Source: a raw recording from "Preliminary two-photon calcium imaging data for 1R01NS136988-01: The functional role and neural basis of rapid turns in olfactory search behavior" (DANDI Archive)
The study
In the fruit fly central complex, GLNO neurons relay self-motion information through the paired noduli to the EPG compass neurons, which track heading. The authors image left and right GLNO neurons in tethered flying flies during mechanical or visual stimulation simulating rotation at different speeds, to ask how mechanosensation helps estimate self-rotation in rapid flight turns (saccades).

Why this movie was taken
It is one recording of many in that collection, a mechanosensory session from a 3-day-old female Drosophila (sub-10; UAS-GCaMP7f;UAS-tdTomato x R76E11-Gal4). The two noduli lie one above the other; which is the fly's left is not stated. Left panel: GCaMP7f, brighter with calcium. Right panel: tdTomato, an activity-independent reference, same field. The file's channel labels appear swapped, so channels were assigned from their dynamics. Frames are about 0.38 s apart (6 raw frames averaged, 15.7 Hz), 0 to 59.67 s, an excerpt of a longer recording, so faster changes are blurred. Background was subtracted and the image smoothed; each panel has its own fixed contrast. Motion and bleaching were not corrected. Stimulus times, wing movements and scale are not available.

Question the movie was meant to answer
Does GLNO calcium signal in each nodulus change during mechanosensory stimulation in flight, and how do the two noduli compare over time?

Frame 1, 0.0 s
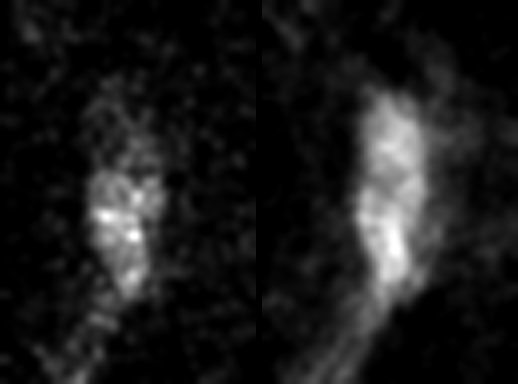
The GLNO neurons' processes fill the two noduli, paired neuropils of the central complex, shown here one above the other. From other work, GLNO cells gather self-motion signals in the lateral accessory lobe and gall and pass them in the noduli to PEN neurons, which shift the EPG heading bump as the fly turns. Because each side has its own GLNO input, a turn can be encoded as a difference between the two noduli, with calcium rising on one side, falling on the other, or both. The experiment asks whether mechanical stimulation in flight, mimicking rotation, drives such changes.

At this moment the pair is asymmetric. GCaMP7f is clearly brighter in the lower nodulus, including a few hot spots that may be active boutons or partly noise, whereas the upper nodulus is only faintly visible. tdTomato fills both noduli, somewhat more strongly in the lower one, and labels the neurite bundle leaving below it. The upper GLNO arbor is therefore present but low in calcium, and the modest tdTomato difference seems too small to explain the GCaMP contrast. Whether this is a resting bias, an ongoing turn signal or a stimulus response cannot be told from one frame without stimulus timing.

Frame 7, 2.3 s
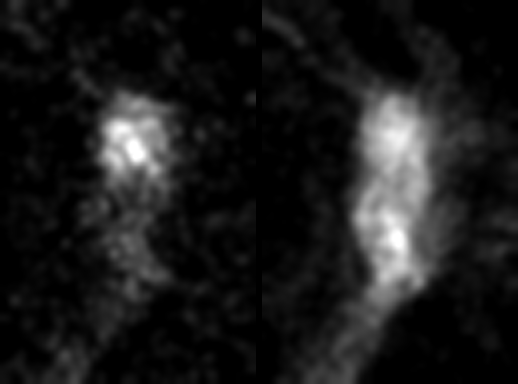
The GLNO pair has reversed its asymmetry: calcium is now high in the upper nodulus and low in the lower one. The lower nodulus brightened further to 0.4 s, then faded over about a second to a modest lead at 1.5 to 1.9 s. The upper nodulus then rose more than threefold within a single frame interval. tdTomato in the upper nodulus rose by only about a tenth, so movement or a focus shift cannot account for the swap. The reversal also argues against the opening imbalance being a fixed bias in labelling or resting calcium.

The slow fall probably combines waning input with calcium clearance and GCaMP7f decay, while the abrupt rise suggests a sudden burst of drive to the other side's GLNO cells. Most of the lower side's decline came before the upper side rose, so it did not need activity there. Its last step, a loss of about a third to its lowest level so far, came in the same interval as the upper surge, which would fit push-pull input. A reversal of sensed rotation would fit, but so would a spontaneous turn by the fly; without stimulus or wing records these cannot be separated.

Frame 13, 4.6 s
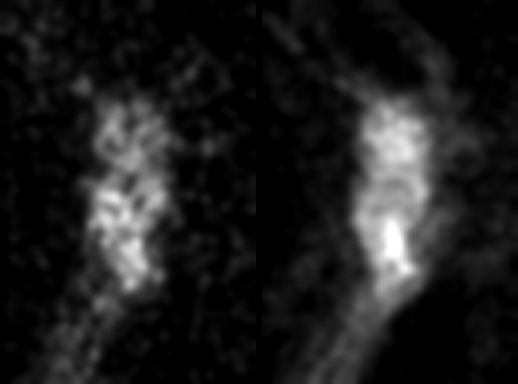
The GLNO pair swings back toward the lower nodulus, this time through a period of overlap. Calcium stayed high in the upper nodulus for nearly two seconds, peaking at 3.1 s, while the lower one stayed low until 3.4 s. By 3.8 s the lower nodulus had more than doubled within one frame interval, while the upper was still bright; the two were matched at 4.2 s, and by 4.6 s the upper had lost a further third and fallen clearly below the lower. tdTomato kept nearly the same pattern, so focus shift is an unlikely cause.

The overlap shows that drive to one side does not silence the other at once, so some of the drive may be separate. Some of it, however, may be GCaMP7f lingering in the upper arbor after its input had dropped. The neurite bundle below also brightened, about one frame after the lower nodulus, suggesting that it carries that side's GLNO processes. A rotation signal swinging back is possible, but stimulus and self-generated turning remain indistinguishable.

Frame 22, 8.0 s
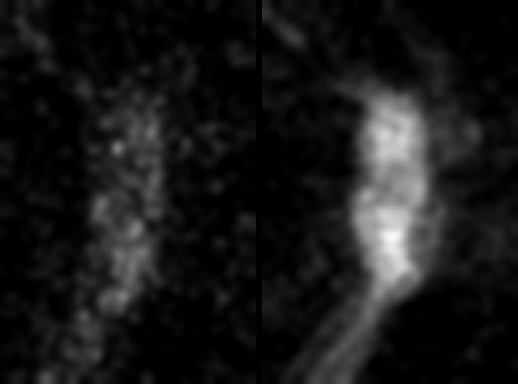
The GLNO neurons pass through a brief shared burst in which the lead crosses from the upper to the lower side. Both arbors hold middle levels until 5.7 s, with the upper rising briefly at 5.4 s. By 6.1 s both have jumped, the upper nearly doubling and slightly ahead. One frame later the upper has dropped by more than a third while the lower climbs to one of its highest levels of the movie, almost twice its partner's. Both then decline, and are dim and close by 7.7 to 8.0 s.

The brain shifts abruptly in the frame of the joint rise, yet tdTomato does not brighten with GCaMP7f, so movement did not create the signal. A sudden movement arriving with calcium on both sides suggests a mechanical jolt or a vigorous flight manoeuvre. The strictly shared part lasts only one frame, and averaging could blur two quick opposite turns into it. The strong left-right difference at 6.5 s would suit a turn signal, with the common input adding to it. With stimulus and wing data missing, the cause remains open.

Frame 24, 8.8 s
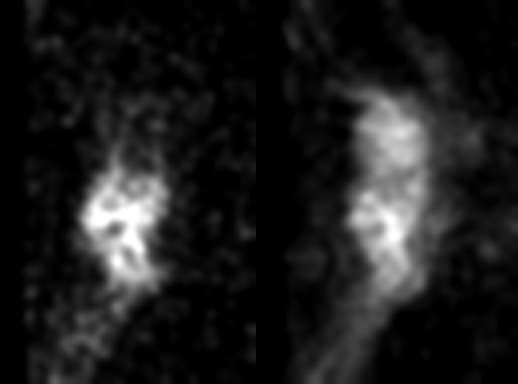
The GLNO pair abruptly returns to one-sided activity. Calcium in the lower nodulus more than doubles within a single frame interval, by 8.4 s, and climbs further at 8.8 s, while the upper nodulus stays quiet and dims slightly. This starts with both sides low, so the lower GLNO cells can be driven without the upper side being active just beforehand. The brain shifts abruptly in the same frame as the surge, so a jolt or a vigorous turn probably arrived then. Such a large left-right difference suits a rotation signal, but the shift does not say whether the fly or the apparatus caused it.

The whole lower nodulus brightens by 8.4 s, most strongly in the part nearest its partner, and the far end catches up by 8.8 s. tdTomato also dims slightly in the far end during the shift, so a changed focal plane contributes to this pattern. Focus alone cannot explain the surge, because tdTomato still fills both noduli. The neurite bundle brightens by about a third at 8.8 s, one frame after the arbor, which supports its link with the lower side.

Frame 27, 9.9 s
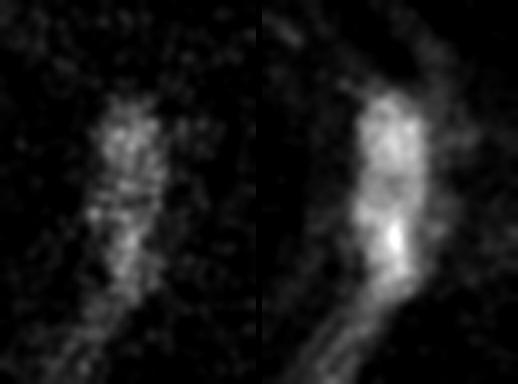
The one-sided burst in the lower GLNO arbor ends, and the pair returns to a low, nearly balanced state. Calcium in the lower nodulus falls steeply from 8.8 to 9.6 s and is dim by 9.9 s, while tdTomato still fills both noduli at similar strength. A fall of about a second, like the opening one, suggests that strong drive stopped soon after 8.8 s, leaving calcium clearance and GCaMP7f decay to shape the tail.

The upper nodulus stays weak until 9.6 s, then brightens modestly by 9.9 s to roughly match its partner. This could be a small opposite drive or release from suppression, but one frame of a weak signal cannot decide. It was not a prompt swap, again fitting partly independent sides.

The brightest GCaMP7f streak at 9.2 s overlaps the densest tdTomato, so the uneven filling noted earlier may partly reflect how densely the processes are packed in the focal plane.

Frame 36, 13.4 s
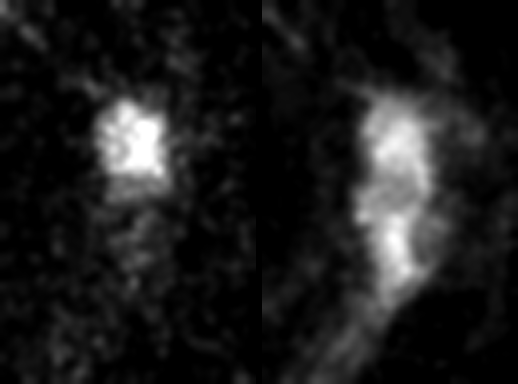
The GLNO pair shifts to sustained one-sided activity in the upper nodulus, delivered in at least two bursts. The modest upper brightening at 9.9 s grew slightly at 10.3 s and eased at 10.7 s, but stayed above the upper arbor's quiet level, so it may have been the start of this episode. Calcium in the upper nodulus climbs strongly from 11.1 s, is high at 11.5 to 12.2 s, sags at 12.6 to 13.0 s and surges within one frame interval to one of its strongest levels by 13.4 s. The lower nodulus sinks below its level at 10.7 s as the upper climbs, and stays there throughout. tdTomato in the upper arbor rises by only a few per cent at 13.4 s, too little to explain the surge.

The dip and rebound suggest repeated drive to the same side, perhaps successive rotations in one direction or successive spontaneous turns. The fall of the quiet side below its resting level fits opposing input. A thin neurite at the upper nodulus's outer end shows GCaMP7f signal during the activity, while the lower bundle also drops below its resting level. This fits each being mainly one side's GLNO fibres.

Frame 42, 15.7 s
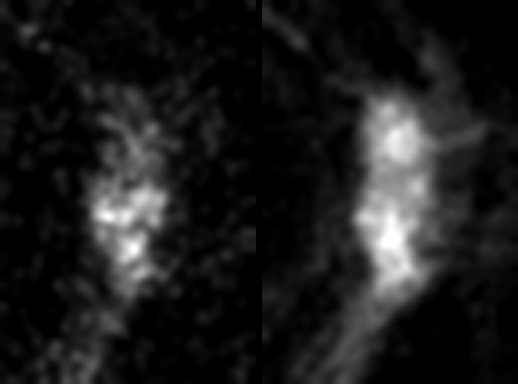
The GLNO pair leaves its upper-sided burst, holds a middle level for about 1.5 s with the upper slightly ahead, then tips toward the lower nodulus. By 13.8 s calcium in the upper nodulus has fallen by a third while the lower one has more than doubled from its quiet level. Both then stay at intermediate levels, the upper leading most at 14.9 s, until the lower arbor brightens at 15.7 s and the upper dims. tdTomato keeps filling both noduli, so focus can contribute little.

The opposite changes at 13.8 and 15.7 s suggest tonic activity that turn-related input pushes up on one side and down on the other, though the earlier shared burst shows the coupling is not strict. The upper fall at 13.8 s is steep but incomplete, settling at a middle level rather than collapsing to the quiet level. Its rate is close to the steepest steps of the earlier fades, so GCaMP7f decay and calcium clearance could set its speed.

The lower bundle regains GCaMP7f signal as the lower arbor recovers, which further supports their link. Whether stimulus or self-generated turning caused the tilt remains unknown.

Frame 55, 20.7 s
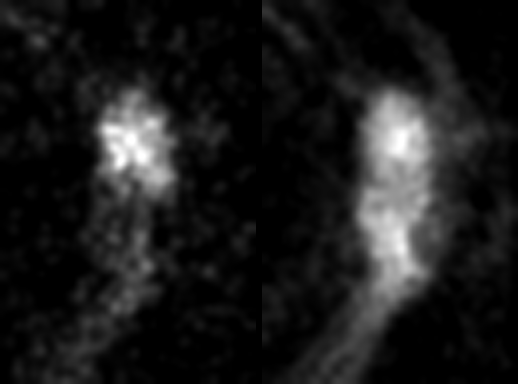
The lower GLNO arbor sustains the episode that began with the tilt at 15.7 s, then drive passes to the upper side. Calcium in the lower nodulus is high at 16.1 to 16.8 s, sags to 17.6 s and is strong again at 18.0 to 18.4 s, a dip and rebound that mirrors the upper side's earlier double burst. It falls over the next second, leaves both noduli dim and nearly equal at 19.9 s, and the upper nodulus more than doubles within one frame interval at 20.7 s.

The upper arbor sits at about half its later balanced level while the lower is most active, then recovers as that activity ends. This supports push-pull input around a tonic level, perhaps with active suppression of the opposite side. tdTomato shifts modestly toward the upper nodulus at 20.7 s, so focus may exaggerate the swap but cannot produce it.

The bundle follows the lower arbor through the episode and still carries resting signal at 20.7 s, with a faint strand crossing the dim lower nodulus. Each GLNO cell serves the nodulus of its own side (PMC6283239), so the strand is probably resting signal in thick lower-side neurites. Successive opposite rotations would fit, as would spontaneous turns.

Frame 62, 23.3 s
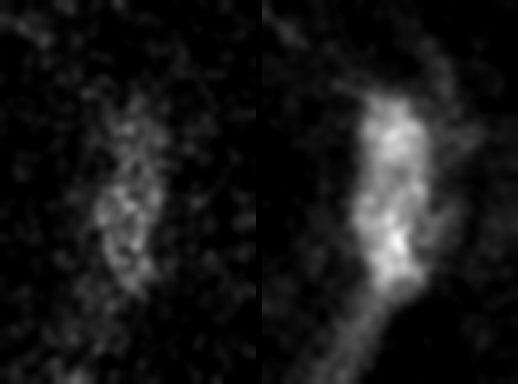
The upper GLNO arbor finishes its burst, and the lead then passes modestly to the lower one. Calcium in the upper nodulus peaks at 21.0 s, is patchier by 21.4 s and falls over more than a second to a modest level at 22.6 to 23.0 s, still ahead of the lower nodulus, which rests at its quiet level. At 23.3 s the upper drops by a third just as the lower nearly doubles. tdTomato still fills both noduli, so loss of focus cannot explain the changes.

The long decline is slower than the steepest falls seen earlier, so input probably waned gradually. The lower side did not rise during most of it, so a fall on one side does not itself excite the other. The opposite step at 23.3 s nevertheless fits push-pull, although it is small and a single frame. The brain shifts briefly at 22.6 s, two frames before it, but that gap is too long to link the two with confidence.

The neurite at the upper nodulus's outer end is visible again during the fade, supporting its link with that arbor. A faint strand crosses the dim lower nodulus at 21.4 s, as before, probably resting signal in thick neurites.

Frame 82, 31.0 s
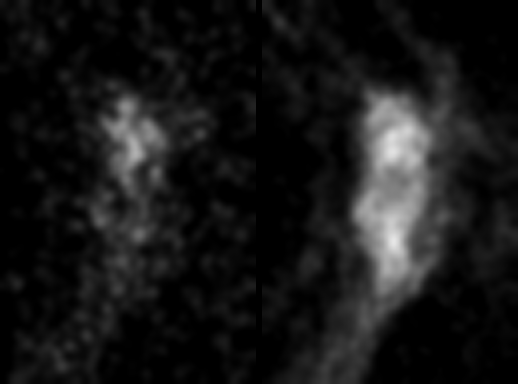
The GLNO pair first extends the lower lean, then turns to repeated activity in the upper arbor. Calcium in the lower nodulus is about twice its partner's at 23.7 to 24.1 s, a weak but real lower-side episode. The upper overtakes it at 24.5 s while the lower stays moderate, and both are dim by 26.0 s. The upper arbor then fires in two short bursts: it nearly triples within one frame interval at 26.4 s, peaking at 26.8 s, and more than doubles at 29.1 s. Each runs down within about 1.5 s to near balance, and a third rise has begun at 31.0 s. tdTomato fills both noduli, so focus cannot explain these swings.

Repeated drive to one side, about 2.5 s apart, would fit successive same-direction rotations or spontaneous turns. The brain shifts abruptly in the very frame of the 26.4 s onset, so that burst probably accompanies a jolt or a vigorous movement. The lower arbor is at its quiet level during both upper bursts and recovers slightly between them, by 28.3 s, which fits opposing input. The shared activity at 24.5 s argues against strict push-pull.

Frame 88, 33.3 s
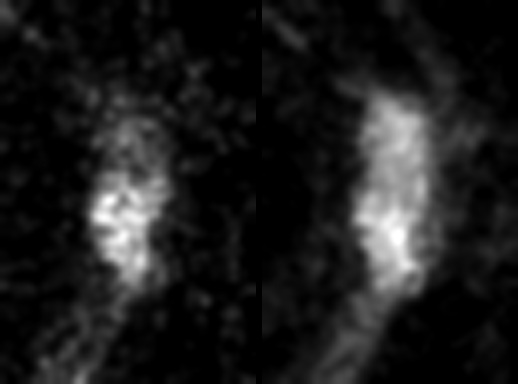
The GLNO pair makes a rapid, nearly complete handover from a sustained upper burst to the lower arbor. Calcium in the upper nodulus almost doubles within one frame interval by 31.4 s and stays high to 32.5 s, while the lower one is at its quiet level. By 32.9 s the upper has dropped by over 40 per cent and the lower has more than doubled to the same middle level; by 33.3 s the lower is bright and the upper weak. tdTomato tilts modestly toward the lower nodulus at the end, so focus may exaggerate the swap but not create it.

With no quiet gap, this exchange favours push-pull input, though frame averaging could blur an even faster switch into the balanced state. The upper fall is among the steepest so far, which suggests that its input was cut off rather than left to wane. The brain shifts at 32.1 to 32.5 s, just before the handover, so a quick reversal of sensed rotation or a vigorous spontaneous turn would both fit.

The bundle falls to its lowest level during the upper burst, then brightens with the lower arbor, again supporting their link. The faint strand in the quiet lower nodulus at 32.1 to 32.5 s is probably resting signal there.

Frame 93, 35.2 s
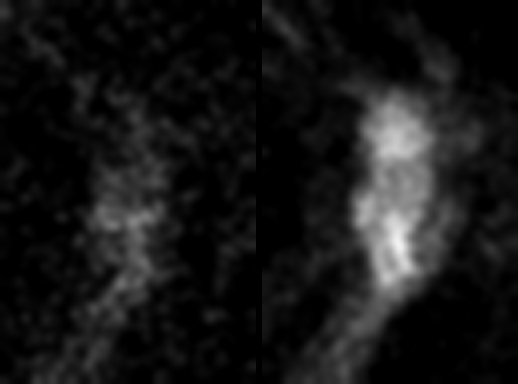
The lower GLNO arbor's burst runs down over nearly two seconds without activity passing back to the upper side. Calcium in the lower nodulus is highest at 33.3 s, already lower by 33.7 s, still moderate at 34.4 s and near the usual balanced level by 35.2 s. This is slower than most earlier falls, so input probably waned gradually rather than stopping abruptly. tdTomato keeps filling both noduli, so loss of focus cannot explain the fade.

The upper arbor does not recover as the lower side fades. It sinks instead, from the balanced level at 33.3 s to its lowest level so far at 35.2 s. Opposing input may therefore outlast the strong lower activity, or a tonic drive shared by both sides may have fallen. Either way, a fall on one side does not by itself release the other. A decaying rotation response or the end of a spontaneous turn would both fit.

The bundle and a strand entering the lower nodulus remain visible as the arbors dim. With the upper side this quiet, the strand is best read as resting signal in the lower side's thicker neurites.

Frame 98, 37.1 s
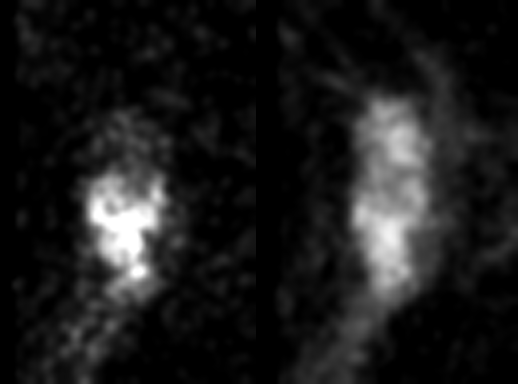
The lower GLNO arbor fires again, with the same side driven twice in a row. Until 36.0 s its calcium stays near the usual balanced level while the upper nodulus remains at its quiet level. Calcium in the lower one then more than doubles within one frame interval by 36.3 s, eases slightly at 36.7 s and is strongest at 37.1 s. The small dip may separate two closely spaced bouts of drive, and the brain shifts as the second begins. tdTomato keeps filling both noduli at similar strength, so a focus shift cannot explain the surge.

The upper arbor stays well below its balanced level throughout, both in the gap between the two lower bursts and during the second. Persistent suppression of that side would fit, as would a simple lack of drive. Like the surge at 8.4 s, the burst shows that the lower side needs no preceding upper activity. A second rotation in the same direction would fit, as would a spontaneous turn.

The bundle brightens by more than half between 36.0 and 36.7 s, about one frame behind the arbor, so it follows lower-side activity with a short delay.

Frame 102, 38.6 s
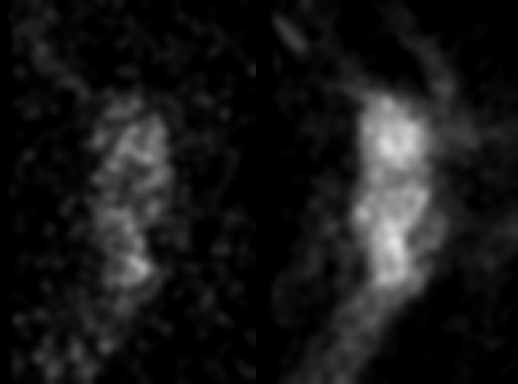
The lower GLNO arbor's second burst runs down over about 1.5 s, and the pair settles into a low, nearly balanced state. Calcium in the lower nodulus is still high at 37.5 s, down by about a quarter at 37.9 s, roughly halved by 38.3 s and lower again at 38.6 s. This graded fall resembles the ending near 9 s, so drive probably dropped soon after 37.1 s, with calcium clearance and GCaMP7f decay adding to the tail.

The upper arbor stays quiet during the fall, then doubles at 38.6 s to the balanced level, as it did at 9.9 s. tdTomato in the upper arbor rises by only a few per cent in that frame, so focus explains little of it. Recovery of tonic activity after suppression, or the start of opposite drive, would both fit this single frame.

The bundle keeps clear signal to 37.9 s and then fades after the lower arbor, supporting their link.

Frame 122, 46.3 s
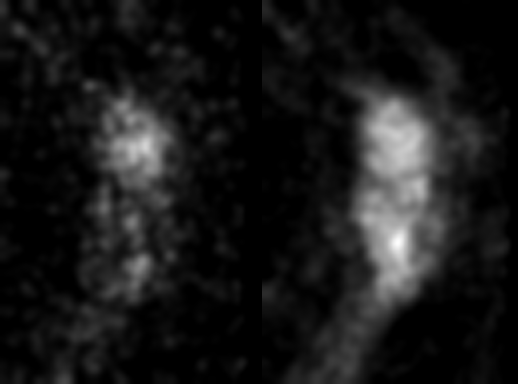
The GLNO pair resumes alternating: activity goes to the upper arbor, then the lower, then back to the upper. The modest upper brightening at 38.6 s was therefore probably the start of opposite drive. Calcium in the upper nodulus is high at 39.8 s and moderate by 41.3 s. The lower one is strongly active at 42.5 s, both are low and nearly equal at 43.6 s, and the upper is intensely active at 45.1 s before fading by 46.3 s.

Each side falls below its level in the balanced state while its partner is most active: the upper at 42.5 s, the lower at 45.1 s. This is good support for push-pull input around tonic activity. tdTomato tilts modestly toward the active side, so focus may exaggerate the contrast but cannot create it.

The upper arbor's outer neurite shows signal at 39.8 and 45.1 s but is nearly lost at 42.5 s, strengthening their link. Alternating rotations or spontaneous turns would both fit.

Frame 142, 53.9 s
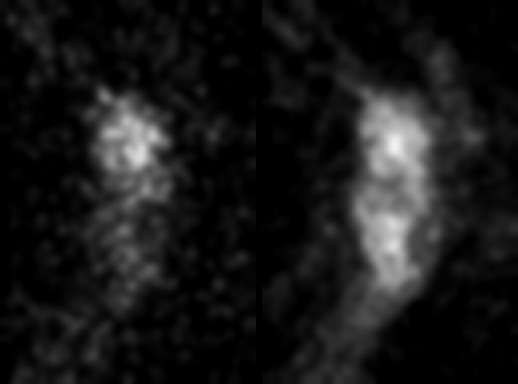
The GLNO pair now favours the upper arbor, which fires three times, with a brief lower lead and a spell of shared activity in between. After both noduli go quiet at 47.4 s, calcium in the upper one is high at 49.0 to 50.1 s while the lower stays weak. By 50.9 s the upper has faded to its quiet level and the lower has more than doubled to take the lead. The upper then surges within one frame interval at 51.3 s and peaks at 51.6 s, while the lower stays moderate. Both are at a similar middle level at 52.4 to 52.8 s, and by 53.9 s the upper is bright again and the lower has fallen back.

The joint activity at 51.3 to 51.6 s shows that strong upper drive need not push the lower side to its quiet level, so push-pull is conditional, probably riding on a shared input such as flight state. The brain shifts from 50.9 to 51.6 s, as at the shared burst at 6.1 s, but tdTomato in the lower nodulus dims, so movement did not create its signal. A jolt or a vigorous manoeuvre would fit.

The bundle shows signal at 52.8 s, with the lower arbor active, and the upper's outer neurite at 50.1 s, supporting their separate links.

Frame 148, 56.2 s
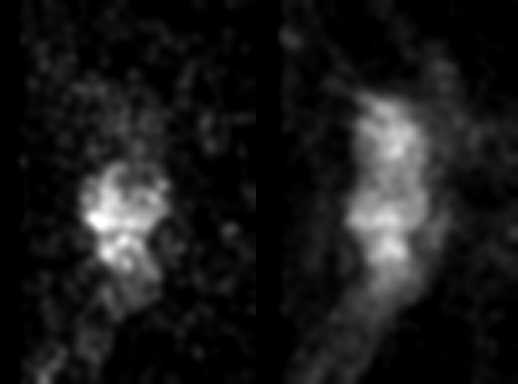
The GLNO pair ends its upper-sided burst gradually, then switches abruptly to the lower arbor. Calcium in the upper nodulus climbs to a peak at 54.3 to 54.7 s and runs down over about a second, leaving both sides dim and nearly equal at 55.8 s. The lower one then more than doubles within a single frame interval by 56.2 s. The graded fall suggests waning input, whereas the surge suggests a sudden burst of drive, much like the first swap at 2.3 s.

The upper arbor drops by a further third at 56.2 s, from the balanced level to its quiet level, which fits opposing input, although it was already falling. The brightest lower branches again lie toward the partner nodulus, as at 8.4 s. tdTomato shows a matching band, so focal plane probably shapes this pattern, but it cannot produce the surge.

The brain begins to shift at 55.8 s, one frame before the lower arbor fires, as abrupt shifts also accompanied the surges at 8.4 and 26.4 s. The bundle brightens slightly with the lower arbor. A mechanical jolt or a vigorous spontaneous turn could cause both the shift and the calcium; without stimulus or wing records, neither can be confirmed.

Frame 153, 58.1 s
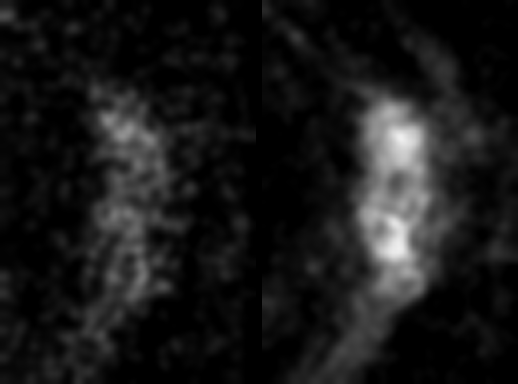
The lower GLNO arbor's burst runs down over about a second and a half, and the pair settles into a low, nearly balanced state. Calcium in the lower nodulus is still high at 56.6 s, clearly reduced by 57.0 s, moderate at 57.4 s and weak by 57.8 s. The abrupt start and graded end suggest a short bout of drive that dropped soon after 56.6 s, with waning input, calcium clearance and GCaMP7f decay shaping the tail. tdTomato stays strong in both noduli, so loss of focus cannot explain the fade.

The upper arbor stays faint until the lower one has largely faded, then almost doubles at 57.8 s and holds at 58.1 s, ending slightly ahead. Similar late recoveries followed the lower bursts ending at 9.9 and 38.6 s, fitting release from suppression or new opposite drive. tdTomato in the upper arbor hardly changes between 57.4 and 58.1 s, so focus cannot explain the recovery.

The bundle dims with the lower arbor but keeps a weak signal, probably baseline GCaMP7f in its neurites.

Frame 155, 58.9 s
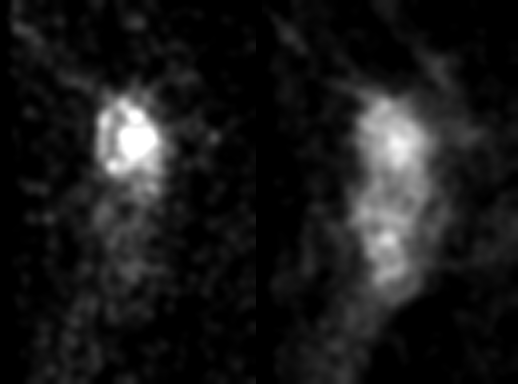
The upper GLNO arbor takes over with one of its strongest bursts, completing a swap from the lower side through a quiet, balanced state. Calcium in the upper nodulus climbs in two steps, doubling by 58.5 s and intense by 58.9 s, so drive probably kept building or calcium kept accumulating over successive spikes. The modest lead at 58.1 s may have been the start of this opposite drive, as at 38.6 s, or release from suppression. tdTomato in the upper arbor rises by less than a tenth, so focus cannot explain the surge, although the hottest spot overlaps its dense core. The brain shifts abruptly in the same frame as the onset, as it did with the upper burst at 26.4 s and the lower burst at 8.4 s. Such movement therefore accompanies activity on either side.

The lower arbor dims slightly, which fits push-pull, but its tdTomato dims too, so this is weak evidence for suppression. The upper arbor's outer neurite gains GCaMP7f signal by 58.9 s while the lower bundle stays faint, supporting their separate links. A reversal of sensed rotation or a spontaneous counter-turn would both fit.

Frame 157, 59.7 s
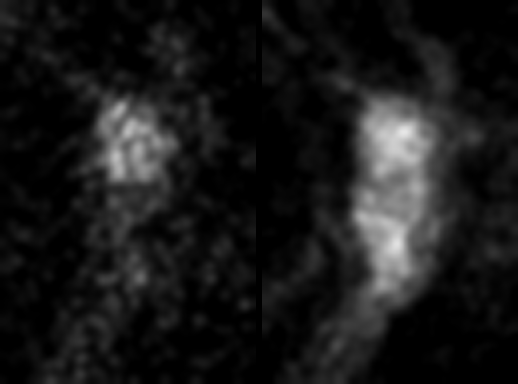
The upper GLNO arbor's burst is already running down, so the strong drive was brief. Calcium in the upper nodulus peaks at 58.9 s, is clearly lower by 59.3 s and only moderate by 59.7 s, though still above its partner. tdTomato in the upper arbor does not fall, so loss of focus cannot explain the decline. Input probably dropped soon after the peak, with calcium clearance and GCaMP7f decay shaping the tail.

The lower arbor stays weak even as its tdTomato recovers, so its low calcium is real and not just a focus effect, as I had cautioned at 58.9 s. It also does not rise as the upper side falls, again arguing against a strict seesaw. The outer neurite's signal fades with the upper arbor.

Over the minute, calcium in both noduli changed repeatedly, mostly one side at a time and occasionally together. That suits a rotation signal riding on shared input, but without stimulus or wing records it cannot be assigned to mechanosensation.

